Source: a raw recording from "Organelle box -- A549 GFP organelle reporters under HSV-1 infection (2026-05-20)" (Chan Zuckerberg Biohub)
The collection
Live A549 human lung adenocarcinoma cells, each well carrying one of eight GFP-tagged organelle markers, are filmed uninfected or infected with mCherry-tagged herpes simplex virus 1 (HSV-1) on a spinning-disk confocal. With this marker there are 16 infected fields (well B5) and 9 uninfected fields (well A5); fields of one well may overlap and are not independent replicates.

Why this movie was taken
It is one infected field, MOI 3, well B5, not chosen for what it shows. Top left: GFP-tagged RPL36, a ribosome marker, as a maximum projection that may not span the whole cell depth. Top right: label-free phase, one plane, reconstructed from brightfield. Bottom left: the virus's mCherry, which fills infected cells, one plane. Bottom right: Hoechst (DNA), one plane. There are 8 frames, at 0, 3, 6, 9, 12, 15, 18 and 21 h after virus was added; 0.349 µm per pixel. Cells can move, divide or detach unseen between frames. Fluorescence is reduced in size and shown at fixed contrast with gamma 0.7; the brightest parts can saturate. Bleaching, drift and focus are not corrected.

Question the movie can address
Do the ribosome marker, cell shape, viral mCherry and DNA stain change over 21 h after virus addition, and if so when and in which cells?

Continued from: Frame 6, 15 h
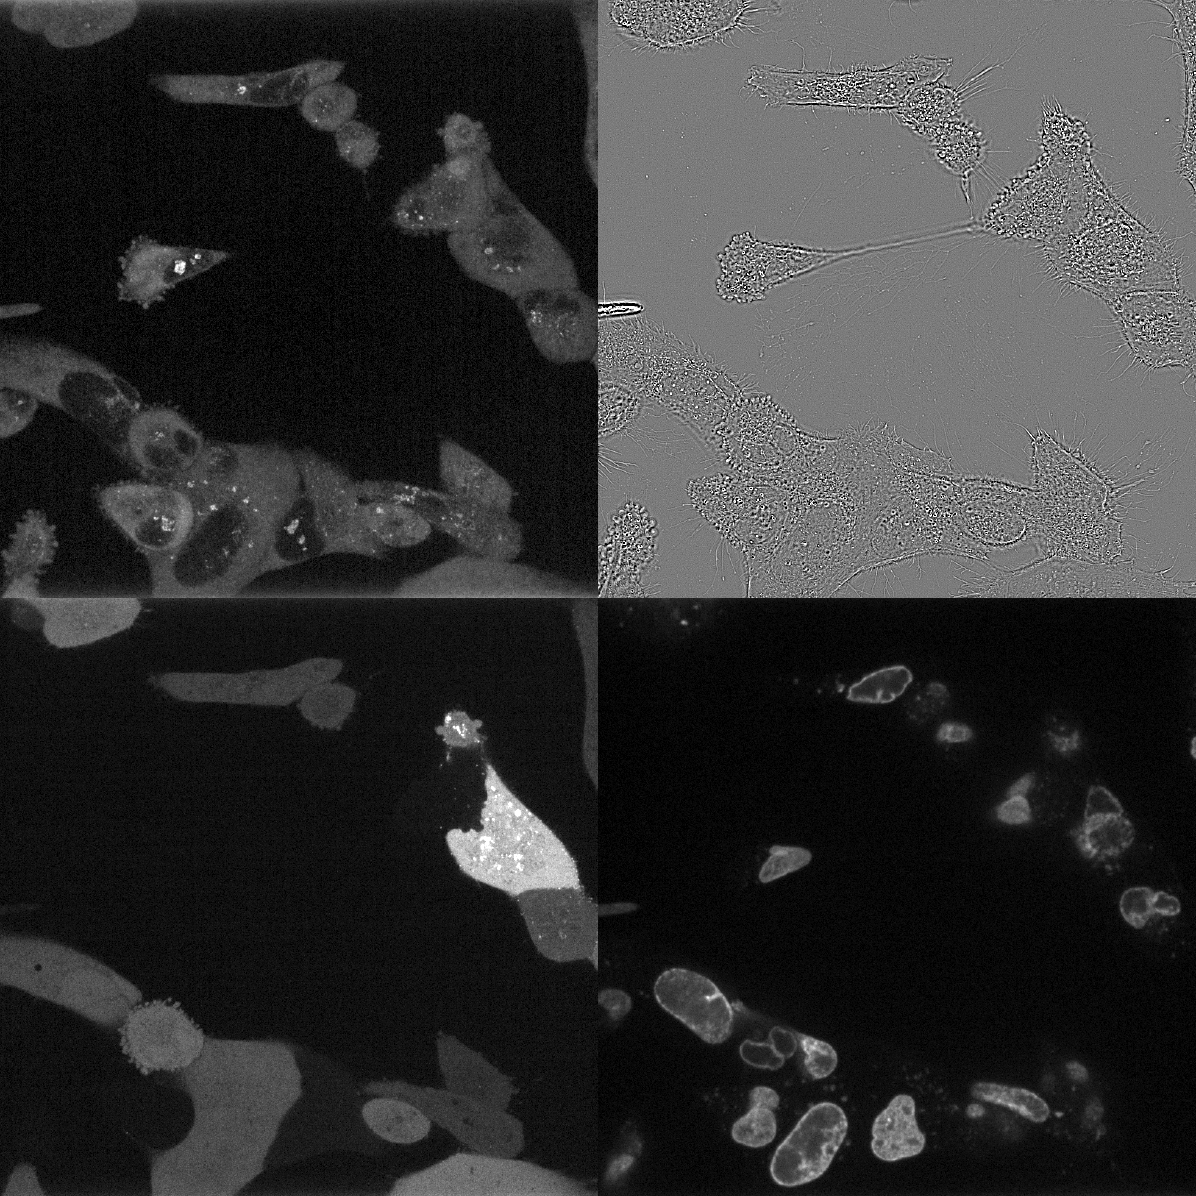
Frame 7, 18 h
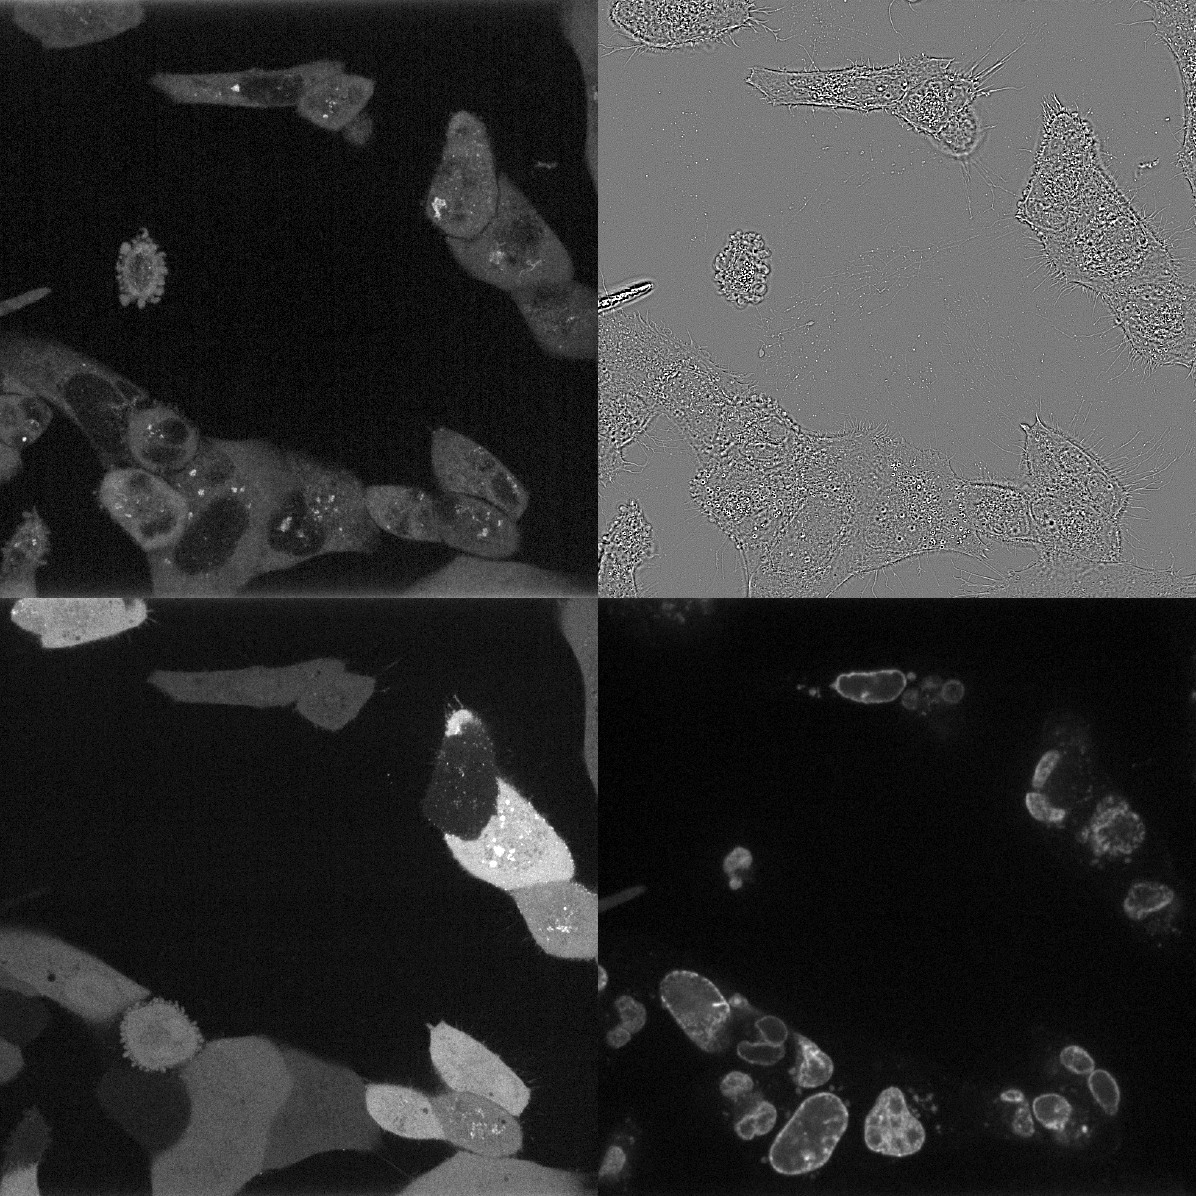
Late-starting cells are now deep in viral expression. In the lower-right group, mCherry climbs steeply, nucleolar RPL36 that was already in pieces at 15 h dims to small specks, and chromatin in several nuclei forms thin rims, probably around replication compartments. The adjoining cell, only weakly positive at 15 h, now fills with mCherry as its compact nucleolar RPL36 scatters into specks, while its chromatin is still coarse. Here, nucleolar break-up seems to precede obvious chromatin clearing.

The cell that moved against the brightest one has elongated, and its faint diffuse fill has more than doubled and now carries puncta, consistent with a slow infection already under way before contact. It nevertheless shows a bright nucleolar RPL36 body. The rounded narrow neighbour is now only a bright cap at its tip, perhaps compressed or dying.

The open-area partner has lost its tether and bright nucleoli, rounding into blebs around a small, lobed nucleus. It remains mCherry-dark, so apoptosis, stress or infection below detection are all possible. The rounded spindle cell has shrunk to a small, dim body against the tapered pair, without clear viral mCherry or a sharp nucleus. Earlier respreading elsewhere warns against calling either dead.

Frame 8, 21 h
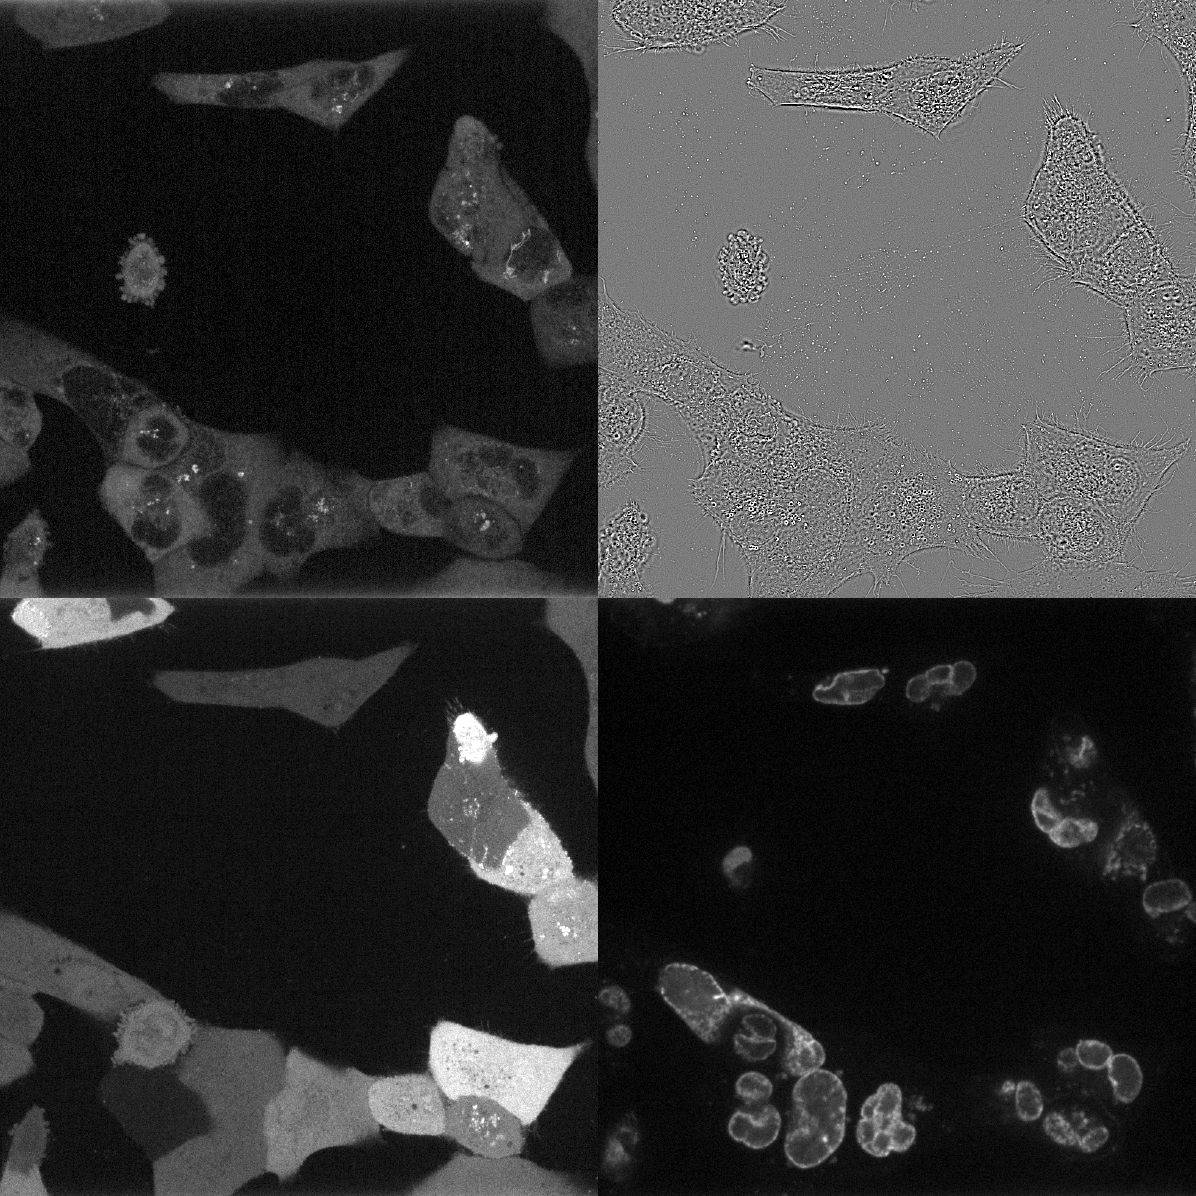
Infection is completing its sequence in the late starters. The cell beside the lower-right group supports the order proposed at 18 h: after its nucleolar RPL36 scattered, its mCherry has risen and its coarse chromatin has become several rimmed chambers, probably around replication compartments. The cell that moved against the brightest one follows: its fill roughly triples as its bright nucleolar RPL36 body breaks into specks and its chromatin is remodelled. Because a faint fill was present before contact, uptake from its neighbour is not needed to explain its infection.

High expression still does not dictate rounding: the uppermost lower-right cell has spread widely while its mCherry climbs steeply, and the elongated pair extends a protrusion at modest, nearly steady mCherry.

The brightest cell keeps losing visible area as its neighbour advances, and its chromatin is patchy. Its remaining RPL36 has gathered into thin, branching threads around the nuclear margin, longer than those at 18 h; these may be displaced nucleolar remnants or aggregates.

The cap is now a compact, blebbed body with fragmented Hoechst, favouring death. The open-area cell stays shrunken and mCherry-dark with a compact nucleus; failure to respread makes death likelier, but not its cause. The small body left by the spindle cell is no longer visible, so it probably detached or died, unless it lies out of view.

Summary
A549 cells import GFP-RPL36 into nucleoli, assemble it into ribosomal subunits and export them; HSV-1 takes over the nucleus where this happens. At 0–3 h the cells were spread, motile and mCherry-dark, with bright nucleolar RPL36. By 6 h many had contracted and some nucleoli looked jagged, with at most a trace of mCherry in one cell; cell cover fell from 66% of the field at 3 h to 32% at 12 h, although some cells later respread. mCherry was clear at 9 h in a few cells and reached most by 15–18 h, with late starters still rising at 21 h. In the cells that could be followed, nucleolar RPL36 broke into dim specks around or after mCherry onset, and chromatin then thinned into rims and chambers, probably around viral replication compartments. Some cytoplasm carried a reticular RPL36 pattern at 12 h that was mostly gone by 15 h; the brightest cell gathered RPL36 into threads around its nucleus at 18–21 h. Fates diverged: high expressers could spread widely, one narrow cell became a blebbed body with fragmented DNA, one mCherry-dark cell shrank, and a small mCherry-dark spindle cell rounded and disappeared. Death is likely for the first two and possible for the third, but its cause is not established.

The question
The movie answers largely yes. All four readouts change: shape by 6 h; mCherry from 9 h, unevenly; nucleolar RPL36 from about 9 h, clearest at 12–21 h; and chromatin from 9–12 h, widespread by 21 h. Three uninfected fields instead closed their gaps, gained nuclei, stayed mCherry-dark and kept bright nucleoli and textured chromatin. Two other infected fields resembled this one. The typical nucleolar RPL36 peak fell about 64% here over 21 h against 25–40% in uninfected fields, and cytoplasmic signal about 29% against 9–14%, so bleaching or crowding can explain only part of the loss. RPL36 break-up and chromatin rims track mCherry in several cells, notably the lower neighbour of the brightest cell and the lower-right group, supporting a link to infection. Shape does not track mCherry level cell by cell. The movie cannot show which mCherry-dark cells were infected. Only one well of each kind was compared, nucleoli in tall, contracted cells may lie outside the imaged depth, and 3 h steps with moving cells limit ordering and identity.

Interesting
1. mCherry puncta appeared in both neighbours of the brightest cell at 12 h, together with a weak diffuse fill. The cell that later migrated against it was already faintly filled at 9–12 h, before contact, and showed puncta only later. The puncta may therefore be made within each infected cell, for example as viral assemblies or vesicles, rather than passed on. Fairly sure of the sequence, unsure of origin. Test: co-culture infected cells with differently labelled uninfected cells, with and without neutralising antibody or endocytosis inhibitors.

2. A lower-cluster cell near background at 15 h is only weakly mCherry-positive at 21 h, yet its chromatin is already chambered and its nucleolar RPL36 dimmed. A small cell at 6 h likewise lacked nucleolar RPL36 before any mCherry. Reporter output may lag or uncouple from nuclear takeover. Moderately sure; overlap and depth are possible. Test: stain ICP4, ICP8 and viral DNA, and compare per-cell mCherry.

3. Contraction at 6 h preceded clear mCherry and was absent from uninfected fields, which kept spreading. It probably follows exposure to virus, through early viral signalling or gene expression, though a difference between wells is not excluded. Moderate confidence. Test: UV-inactivated virus, more wells, and frequent imaging with nucleolin or fibrillarin and pre-rRNA labelling.

